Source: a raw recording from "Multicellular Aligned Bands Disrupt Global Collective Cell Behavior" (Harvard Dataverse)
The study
The authors confine primary pig aortic valve interstitial cells to microcontact-printed circular collagen islands, nominally 400 µm across, on polyacrylamide gels of about 20 kPa, and study how the cells in these confined groups organise and behave collectively. Files are unlabelled, so the cell type is inferred from the paper.

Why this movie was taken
It is one of a set of 24 h time-lapses of untreated islands; other experiments imaged islands daily, with or without calcium depletion. One island is shown. Grey is phase contrast; red, where present, is the authors' overlay, inferred to be propidium iodide (nuclei of dead cells), reportedly applied at the start. Red brightness is uncalibrated and changes across the whole experiment, so fading does not show recovery or clearance. 50 frames; 30 min per frame (about 24.5 h) and about 1 µm per pixel are inferred, not recorded. Culture age at the start is unknown; no stimulus is recorded. The crop follows the island; black margins lie outside the camera field and may move. Abrupt whole-frame focus or shading changes are artefacts. Grey was divided by each frame's median.

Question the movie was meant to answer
How do the arrangement, shape, movement and survival of cells in a confined island change, if at all, over about a day, and where?

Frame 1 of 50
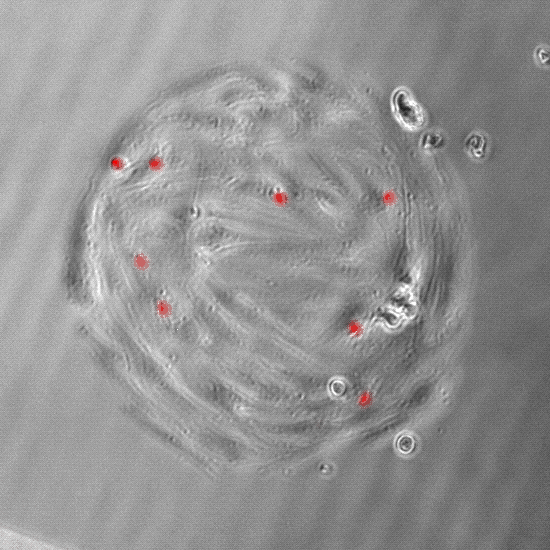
Aortic valve interstitial cells are the fibroblast-like cells that maintain the valve's matrix; when activated, they pull on it through actomyosin stress fibres and integrin adhesions. Here a collagen disc gives them somewhere to adhere and the surrounding bare gel does not, so they form a multicellular sheet with a fixed edge. In other contractile cells, such confinement aligns cells along the boundary and concentrates tension there, while cell-cell junctions carry force across the group. The movie asks whether that arrangement holds for a day, and where cells move, detach or die.

At the start the island is already confluent and organised. Long, thin cells curve with the margin, clearest along the right and lower-left rims, while inside, elongated cells or fibre bundles cross the disc and fan out from a spot left of centre, so the interior does not simply follow the edge. Cell borders are hard to resolve, probably because the cells are flat and overlapping.

Propidium iodide marks about eight nuclei whose membranes have failed, scattered mostly in the outer half, with one nearer the middle. These deaths precede the movie, so their cause is unknown. Rounded, phase-bright bodies on and beside the island, including a clump inside the right rim, are probably loosely attached or dying cells; most lack the dye.

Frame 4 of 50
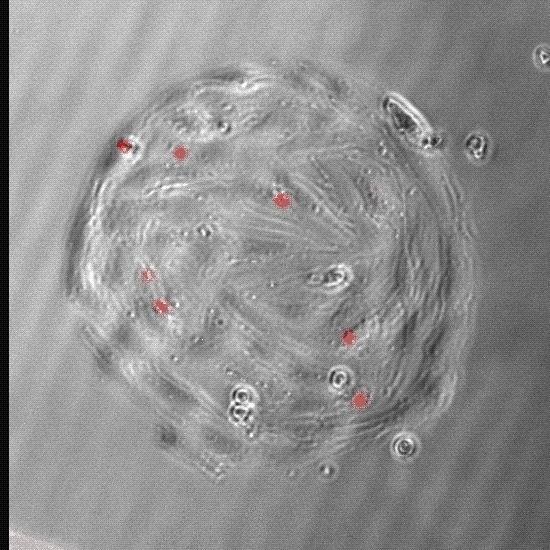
The island's cells keep shifting inside a stable margin. Rim cells stay curved along the collagen edge, while the interior fan left of centre loses definition. Membrane-failed nuclei show the traffic unevenly: the inner one of the upper-left pair travels inward along the sheet, a left-side one drifts the other way, and the central one barely moves. Living neighbours probably carry them passively, by local crawling rather than whole-island rotation.

The clump inside the right rim is gone by the first step, which fits loose attachment, though respreading is possible. A smooth round cell then appears right of centre and has elongated by now, while a rounded pair sits in the lower part. Mitotic rounding and division could explain both, but so could settling or blebbing cells. Outside the upper-right rim, a bright cell lengthens along the edge, perhaps beginning to spread.

No new dye-marked nucleus is evident within the island; the right-hand one merely fades. A dye-positive round body lies on the bare gel outside for a single step and is then gone, so it was probably a loose dead cell drifting through, a reminder that round cells can also settle from the medium.

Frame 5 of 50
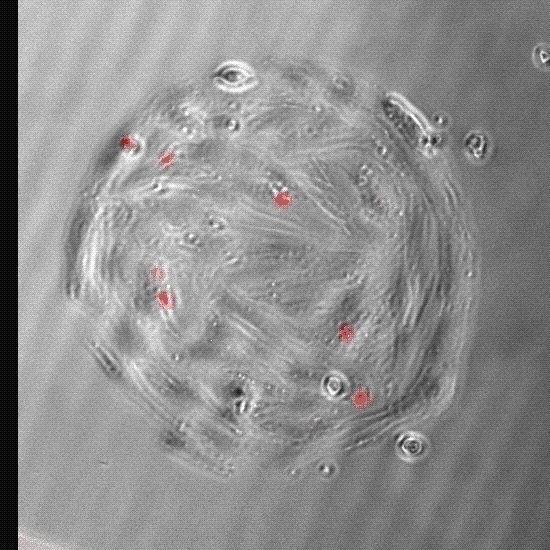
A cell on the upper rim has probably begun rounding for mitosis: where there was only flat, streaky margin, a phase-bright, lens-shaped cell now stands up, still tapered along the collagen edge. Mitotic rounding combines loosened adhesions with cortical tension and swelling, and fits within one 30-minute step. The cell excludes propidium iodide, but early death or a loosely attached cell settling there could look similar.

Meanwhile the elongated bright cell right of centre has merged into the sheet, and the lower rounded pair has lost most of its bright outline. Flattening after division would explain both and modestly strengthens that reading, although detachment remains possible for either. The single round cell nearby persists.

The upper-left inner dead nucleus, which had travelled inward, now moves back toward the rim, while the left-side pair shifts inward and the central one stays put. Local, reversible jostling by neighbours fits better than a steady current. No new dye-marked nucleus appears.

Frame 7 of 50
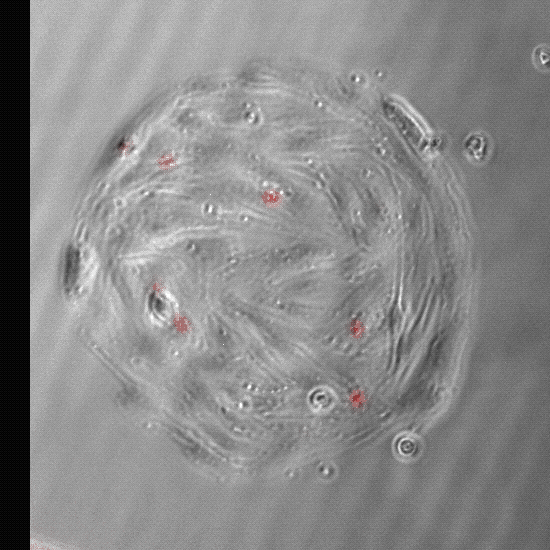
The upper-rim cell that stood up has flattened within one step, leaving only streaks along the collagen edge, and now even those blend into the rim. Rapid rounding and respreading fits mitosis, in which daughters rebuild their adhesions, but no daughter pair is resolved, so detachment or brief retraction remains possible.

Two more living cells now change shape on the left. A thick, phase-bright oval cell stands up between the two dead nuclei, which have moved apart and toward the lower rim. It may be rounding for mitosis, perhaps helping to separate them. At the left margin, a long flat band has gathered into a shorter, taller body, suggesting that a rim cell is contracting or rounding. Neither cell takes up propidium iodide.

A bright ridge of aligned cells or fibres has also formed from near the left rim toward the middle and persists, probably marking local realignment under tension. The lower round cell stays round, making a brief mitosis less likely there.

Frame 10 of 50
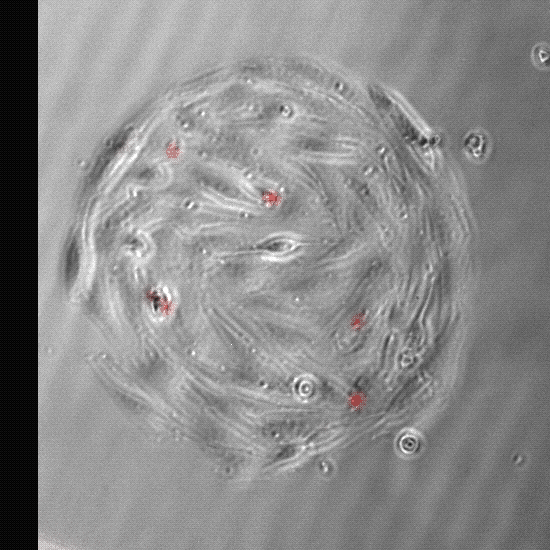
The island is still turning over its living cells: several round up and flatten within about an hour at scattered sites, which fits ongoing mitosis in a confluent sheet. The left oval cell becomes two-lobed in one step, as in cytokinesis, though blebbing looks similar. Its bright outline then fades to a compact clump as the two dead nuclei draw together, perhaps because the cell between them has respread or collapsed. A second cell stands up just above and shrinks to an irregular remnant; others round inside the right rim and near the lower rim, then flatten. No daughters can be followed with confidence.

In the middle, a living cell now bulges into a spindle with long tapered processes, either retracting before rounding or crawling over its neighbours. Outside the upper-right rim, the once-rounded bright cell has kept thinning and lengthening along the margin, so it is spreading against the edge rather than dying.

The left-rim cell has lengthened again along the collagen edge, favouring reversible contraction over mitosis. The ridge I called persistent has broken up, so that alignment was transient. The lower round cell remains round, and no new dye-marked nucleus is evident.

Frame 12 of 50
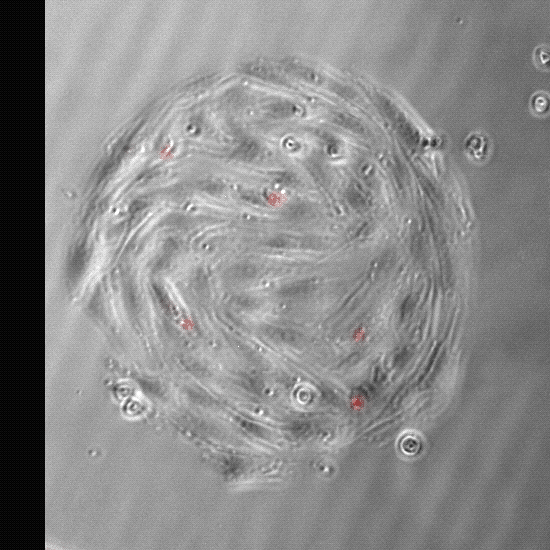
Cell division now looks like the best explanation for much of the rounding. The spindle-shaped cell in the middle drew in its processes and became a tight two-lobed pair within one step, then flattened into the sheet by the next, so it was probably rounding for mitosis, not crawling over neighbours. Two more living pairs appeared at that same step: one beside the central dead nucleus also respread, while the one in the upper interior has become two separate round cells, probably daughters moving apart before they flatten. Three near-simultaneous divisions could be chance.

A touching round pair now sits on the lower-left rim, perhaps another division, although its abrupt appearance also fits loose cells landing there.

The left clump has stretched into a spindle carrying only one resolved dye mark, perhaps a neighbour spreading past a dead nucleus. Around it, living cells sweep from the left rim into a curved interior arc, so alignment reforms as divisions disturb it. The lower round cell persists, and no new dye-marked nucleus is evident.

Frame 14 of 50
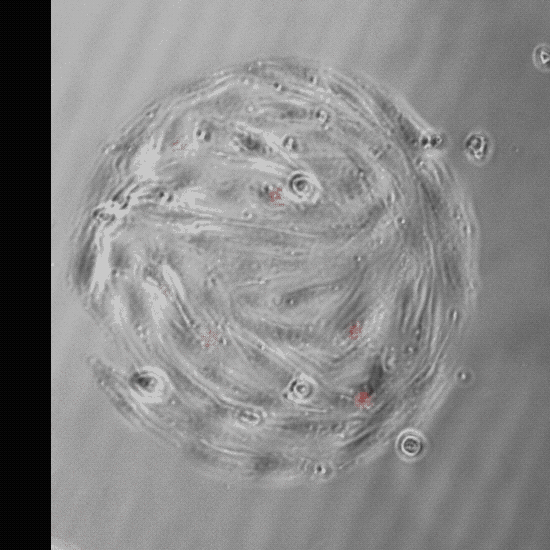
Division still best explains the rounding, now with clearer respreading. On the lower-left rim, the round pair has gone within one step and flat, streaky cells occupy the notch there. Daughters rebuilding adhesions on collagen would explain this better than loose cells merely landing, although neither was followed. A tight two-lobed pair appears in the lower interior and shrinks to a low remnant one step later, also fitting division. The upper-interior pair has largely flattened too.

Rounding continues elsewhere: a left-rim cell stands up, then collapses into streaks, while new round cells appear beside the central dead nucleus and just inside the lower-left rim. The lower round cell persists.

The left-rim arc has straightened into a band across the upper middle, so alignment is still shifting. Below it, a cell extends a long process as the nearby dead nucleus travels inward, probably carried along; its faint partner was briefly resolved behind it, so the two have separated. Clipped brightness exaggerates the left side. No new dye-marked nucleus is evident.

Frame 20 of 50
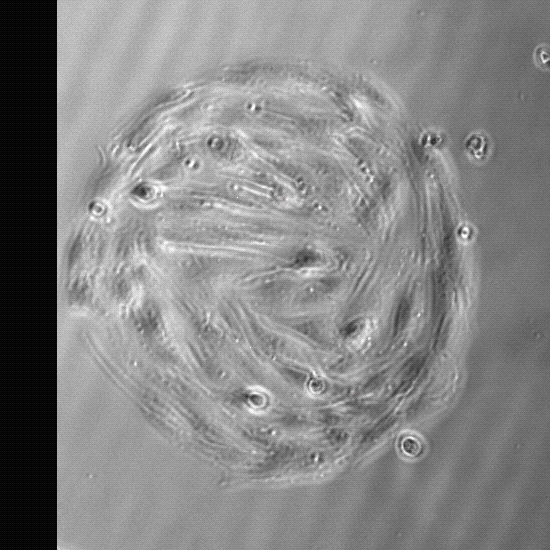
Living cells keep dividing, and their shape sequences now make mitosis the strongest reading of much of the rounding. In the middle, a spindle thickens, becomes an elongated body with a blebbed outline one step later, then flattens by the next, as expected when cytokinesis is followed by daughters rebuilding adhesions. The round cell inside the lower-left rim takes the same course, and one in the upper-left band becomes lobed and respreads. An upper-right cell becomes a round pair. A large round left-rim cell settles over about an hour, without a resolved pair.

Despite this turnover, alignment sharpens: cells diverge from a point left of centre, horizontal above and oblique below, while the right rim stays circumferential. In other spindle-cell layers, such junctions are orientational defects that confinement forces; that probably applies here.

The lower round cell persists. Propidium iodide fades from view, and it does so on sister islands at the same time, so the loss belongs to the staining or imaging and does not show clearance of dead nuclei. No new marked nucleus is evident.

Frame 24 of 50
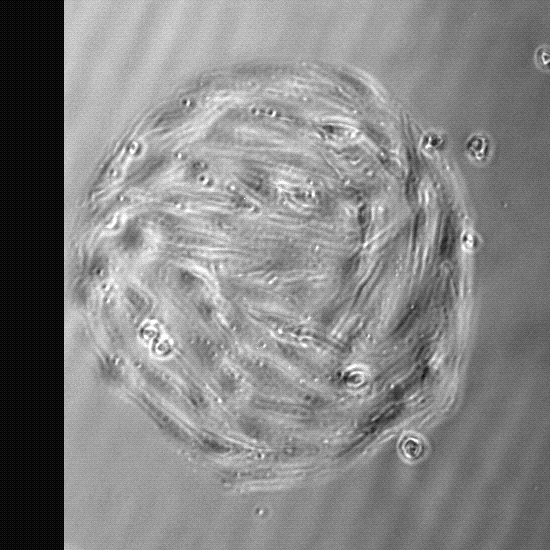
Division remains the best explanation for the rounding, with its clearest sequence yet on the lower left. A cell there thickens, rounds into a bright oval, then becomes two touching round bodies within successive steps, as expected of cytokinesis. The pair lies roughly along the local oblique alignment; in other elongated cells, the spindle often follows the cell's long axis, so daughters could inherit the sheet's direction.

The left oval cell turns lobed and flattens within two steps. In the lower middle, a spindle rounds and then respreads, while a blebbed, two-lobed body overlapping the persistent round cell soon loses its height. That round cell then moves about 40 µm across the sheet toward the right over two hours without flattening, still well inside the rim, so it is probably loosely attached and pushed or carried by neighbours.

The left rim smooths as its protruding shoulder disappears, perhaps through contraction or respreading. Inside, the horizontal and oblique domains survive, so division disturbs the order locally without erasing it. The dye signal is blank here, as on sister islands, so new deaths cannot be judged.

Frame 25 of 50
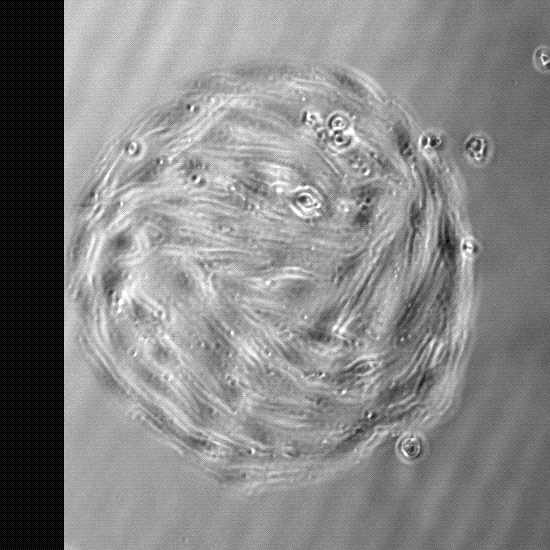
Division and respreading continue, each fitting within a single step. The lower-left pair has lost its height, leaving a flat, slightly granular patch in line with the oblique cells, which fits daughters rebuilding adhesions, although neither can be followed. In the upper right, a low spindle has become two touching round bodies, probably passing through rounding and cytokinesis between frames; small blebs beside them leave blebbing or early death possible.

That pair lies across the former spindle's long axis, which weakens my suggestion that daughters inherit the sheet's direction, unless the pair turned unseen. In the middle, a low, streaky cell has rounded into a bright oval, probably entering mitosis.

The persistent round cell, unspread since the start, is no longer round: a low spindle now lies where it sat in the lower right. It has probably attached and spread at last, although it could have come off a neighbour that flattened beneath it. The separate round body beyond the lower-right margin has not moved.

Cells along the left rim now form clearer circumferential streaks, so edge alignment is being restored there while the interior domains persist. The dye signal is still blank, so survival cannot be read.

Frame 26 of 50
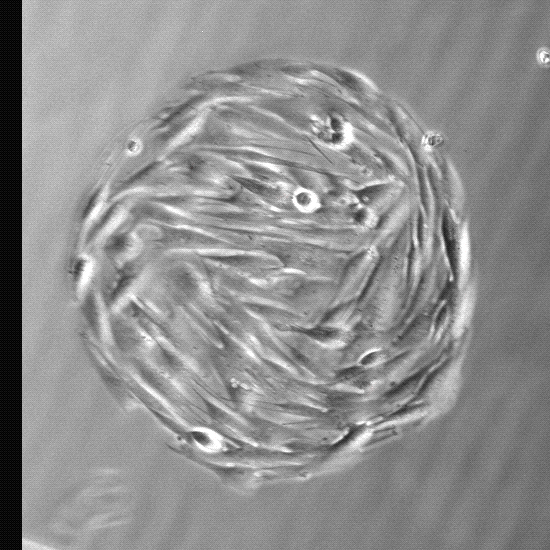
The sheet has kept its organisation through an abrupt shift in field and focus, while its loosest cells have gone. The round body that sat just outside the lower-right margin, the cell outside the upper-right margin and the small body on the right rim all vanish in this step. This supports weak attachment, and a disturbance such as dish handling or a medium change probably dislodged them, though none is recorded.

The attached cells now resolve as individual, overlapping spindles, horizontal across the upper interior, oblique below and circumferential at the right rim. The blurred borders I attributed to flat, overlapping cells were therefore partly focus.

The central oval cell has become smooth and round, consistent with mitotic rounding. Raised cells on the left and lower-left rims may also be entering mitosis or contracting, but refocusing could exaggerate their height. The upper-right pair looks more compact and remains ambiguous between division and blebbing. Very faint dye returns near the old central and lower-right dead nuclei, so at least some of these remain in the sheet rather than having been cleared; the weak stain says little about the rest.

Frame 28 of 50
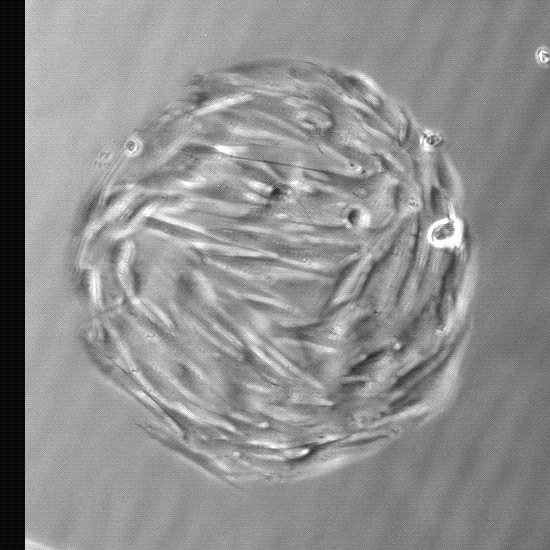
Division continues at the rim as well as inside the sheet. The raised lower-left rim cell becomes a two-lobed pair within one step, then merges into flat, edge-aligned streaks by the next. This fits cytokinesis followed by daughters regaining adhesion, so its earlier height was not just refocusing. The ambiguous upper-right pair also loses its height and blebs, leaving a low, outlined patch; that favours division over death, though neither daughter can be followed.

The central round cell shrinks and flattens to a compact dark body without showing two lobes, so division between frames, simple respreading or collapse all remain possible. A faint dye trace beside it is probably the old central dead nucleus, not a new death.

On the right rim, a long spindle thickens, then gathers into a large, bright rounded cell, probably entering mitosis. The left-rim cell instead lengthens along the collagen edge. Horizontal, oblique and circumferential domains persist, so neighbours apparently hold the alignment while individual cells round up.

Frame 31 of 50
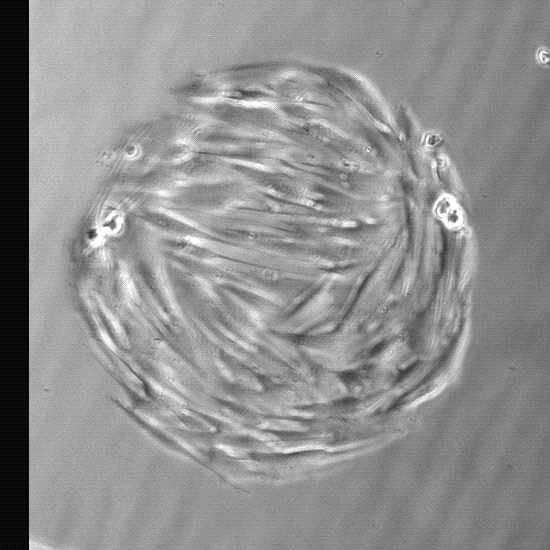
The right-rim cell now departs from the quick divisions seen elsewhere. Its smooth round body breaks into a blebbed string bulging past the collagen edge, gathers into a many-lobed cluster, then tightens into two joined lobes. It stays raised for about 90 minutes, whereas earlier cells flattened within a step or two. Such vigorous blebbing means the cortex is contracting hard with little adhesion: troubled or delayed cytokinesis and early apoptosis both fit, so my mitotic reading is less secure. Absence of dye cannot decide, since apoptotic membranes stay sealed early and the stain is now very weak.

A left-rim cell also rounds and blebs, its fate open. At the upper left the margin itself gives way: rim cells withdraw, leaving a smooth crescent crossed only by thin streaks. Contraction may have outpulled edge adhesion, or rim cells may have moved on. The second is plausible because the outer belt is now moving together, its cells streaming anticlockwise along the collagen edge while the interior does not turn with them. On this island, confinement has turned edge alignment into directed traffic.

The small dark central body disappears into the sheet, making simple respreading likelier than persistent collapse. Horizontal cells now run more evenly parallel, so local order is improving despite activity at the rim.

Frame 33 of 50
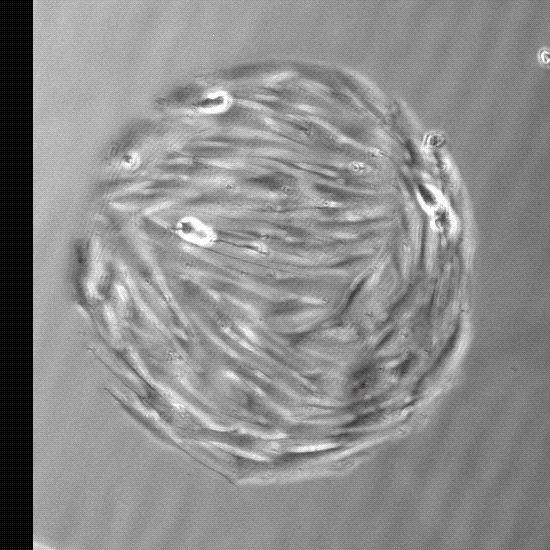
The right-rim cell now looks more like a slow division than a death. Its two joined lobes move apart, then lengthen end to end along the collagen edge as their bright outline shrinks, as expected of daughters regaining adhesion under circumferential guidance. Earlier I left apoptosis equally open; respreading now makes it less likely. The blebbed left-rim cell also loses its height within one step, leaving flat, edge-aligned streaks, though no daughters can be followed.

Two other living cells round up and stay raised for both steps, one near the upper-left rim and one left of centre. The latter probably arose from a horizontal spindle already there, and it keeps thin processes along the local alignment, the longer ending in a small bead. These are probably retraction fibres, which in other cells anchor a rounded mitotic cell and help orient its spindle.

Around it, the left-hand divergence point persists and horizontal order survives. The only dye is a faint trace at old dead nuclei, so these stay embedded in the sheet.

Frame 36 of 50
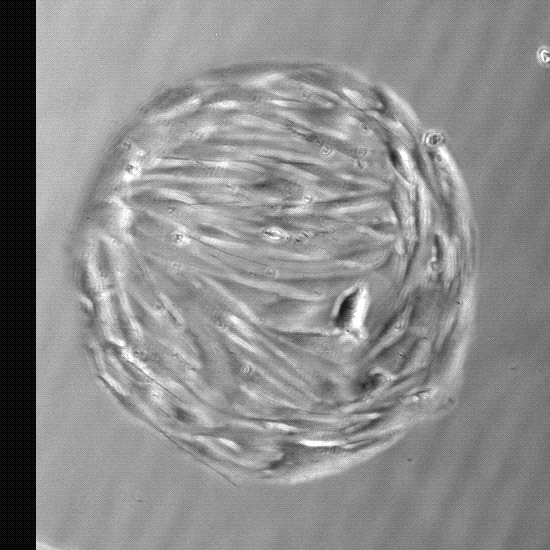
Cell division is now clearest left of centre. The rounded cell with retraction fibres becomes two touching lobes within one step, then loses its height, leaving small remnants at either end of its former axis, one near the bead. The lobes lie along the horizontal alignment, which strengthens the idea that daughters can inherit the sheet's direction, although the upper-right pair did not, and the remnants cannot be proved to be the daughters.

On the right rim, the two bodies have separated along the collagen edge. The upper one briefly rounds, then lengthens and flattens, while the lower becomes a thin, irregular cell. This favours slow division over death, but the lower cell's health is uncertain. The upper-left rim cell flattens without a resolved pair.

Where horizontal and right-rim cells meet, a dark oblique spindle abruptly shortens into a tall, angular body, probably contracting or entering mitosis.

Cells cover the upper-left crescent again, about two to three hours after it emptied, so the collagen there stayed adhesive and the gap was temporary. The outer belt keeps streaming anticlockwise, which may help refill it, and the alignment domains persist. Only faint traces mark old dead nuclei.

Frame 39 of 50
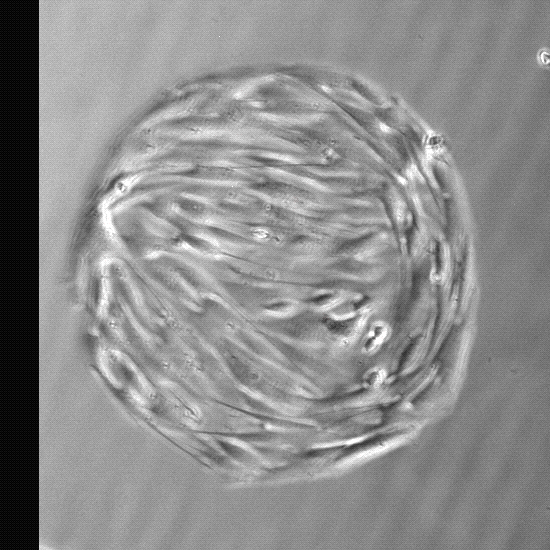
Several neighbouring cells divide in quick succession at the lower right of the interior, where horizontal cells meet the circumferential rim. The angular cell drew in to a smooth, bright-outlined body, became two unequal lobes, then flattened, so it was rounding for mitosis rather than merely contracting. Beside it, a spindle thickened, became a two-lobed pair, then gave way to two low spindles lying nearly end to end. These are probably its daughters regaining adhesion along the horizontal alignment; the angular cell's lobes lay more steeply, so daughters do not always follow the local direction.

A third cell rounded nearby and is now two-lobed, while a fourth stands up below it, still unresolved. Related cells cycling together could explain the cluster, as could local conditions or chance.

At the left rim, the horizontal and oblique domains now meet at a sharp, bright wedge, so the divergence point lies nearer the edge, perhaps because cells there are pulling or piling up. Only faint dye traces near old dead nuclei remain.

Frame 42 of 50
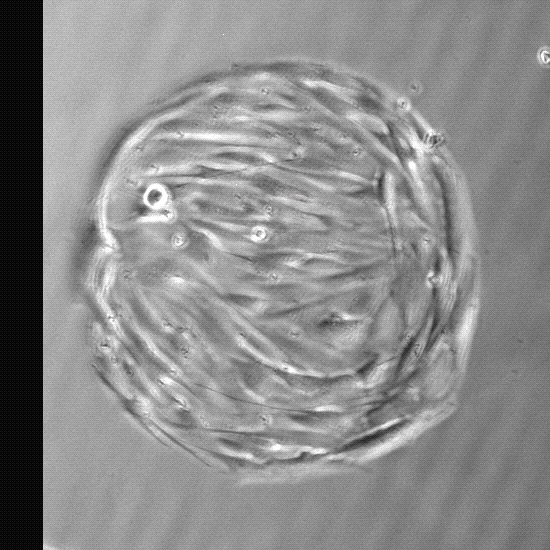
The left-rim wedge has come apart, so what I read as a sharpened divergence point was short-lived. Its bright ridge first folded into a thick oblique band anchored at the edge. Within the next step the band was gone: cells above now follow a smooth circumferential arc, the margin is kinked below, and a bright, smooth round cell stands just inside. Probably a tensed cell in that band let go and rounded, for mitosis or by contracting; its fate will tell.

The lower-right cluster has flattened, and oblique cells there now sweep in a continuous curve toward the right rim, so order recovers after these probable divisions. A lower-rim cell rounded and flattened within a step, and an upper-right cell became a row of round bodies before flattening, fitting division, though small bodies left outside it keep blebbing possible.

Two small round bodies persist without spreading, one in the left interior and one nearer the middle. They match the remnants left by the earlier left-of-centre pair, and look more like fragments than daughters. Only faint traces mark old dead nuclei.

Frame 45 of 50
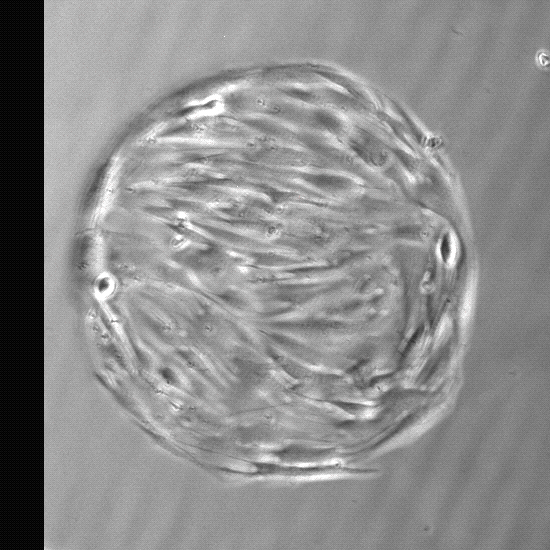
The round cell left by the broken wedge was probably in mitosis: it becomes a tight, oblique two-lobed body within one step, then loses its height by the next, as expected of cytokinesis and respreading. This makes simple contraction less likely, although its daughters cannot be picked out among the flat spindles.

Rounding now shifts toward the edge. An upper-left rim cell rounds and then stretches into a lobed body along the collagen margin, probably dividing along the local alignment. A lower-left cell stands up, blebbed, and flattens within a step. Two more cells have just rounded, one where the left rim was kinked and a tall oval on the right rim; their fates are open.

The kink has smoothed as the left-rim cells draw into a narrow, taut bundle, and a smooth strip lies between it and the tips of the interior cells, probably covered by very flat cells or left thin when the wedge let go. Horizontal cells above are now almost perfectly parallel, while the outer belt still streams anticlockwise. One small interior body loses its bright outline while the other persists unspread, still suggesting fragments. Only faint old dye remains.

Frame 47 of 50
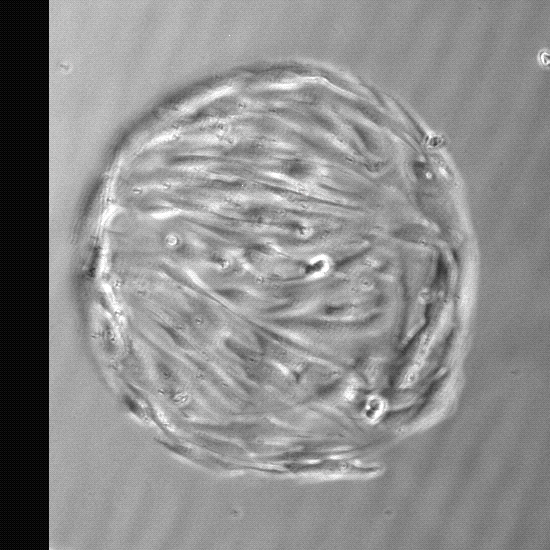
Both rim cells whose fates were open now look like divisions. The left one becomes two touching lobes within one step, then flattens into streaks along the smoothed margin. The tall oval on the right rim splits into a round body and a longer one, end to end along the edge, and both lose height by the next step, as expected of daughters regaining adhesion under circumferential guidance. The upper-left lobed cell also flattens, though its daughters cannot be followed.

Three more cells round up together. The lower-left rim cell flattens within a step without a resolved pair, so brief contraction remains possible. The one near the centre becomes an oblique, lobed body, probably in cytokinesis, while the lower-right one stays round but turns uneven inside, its outcome open.

The oblique domain now has a sharper, longer border running from the left toward the lower right, so alignment again survives this turnover. One small left-interior body still has not spread, supporting a fragment. Only the old central dead nucleus still shows a faint dye trace.

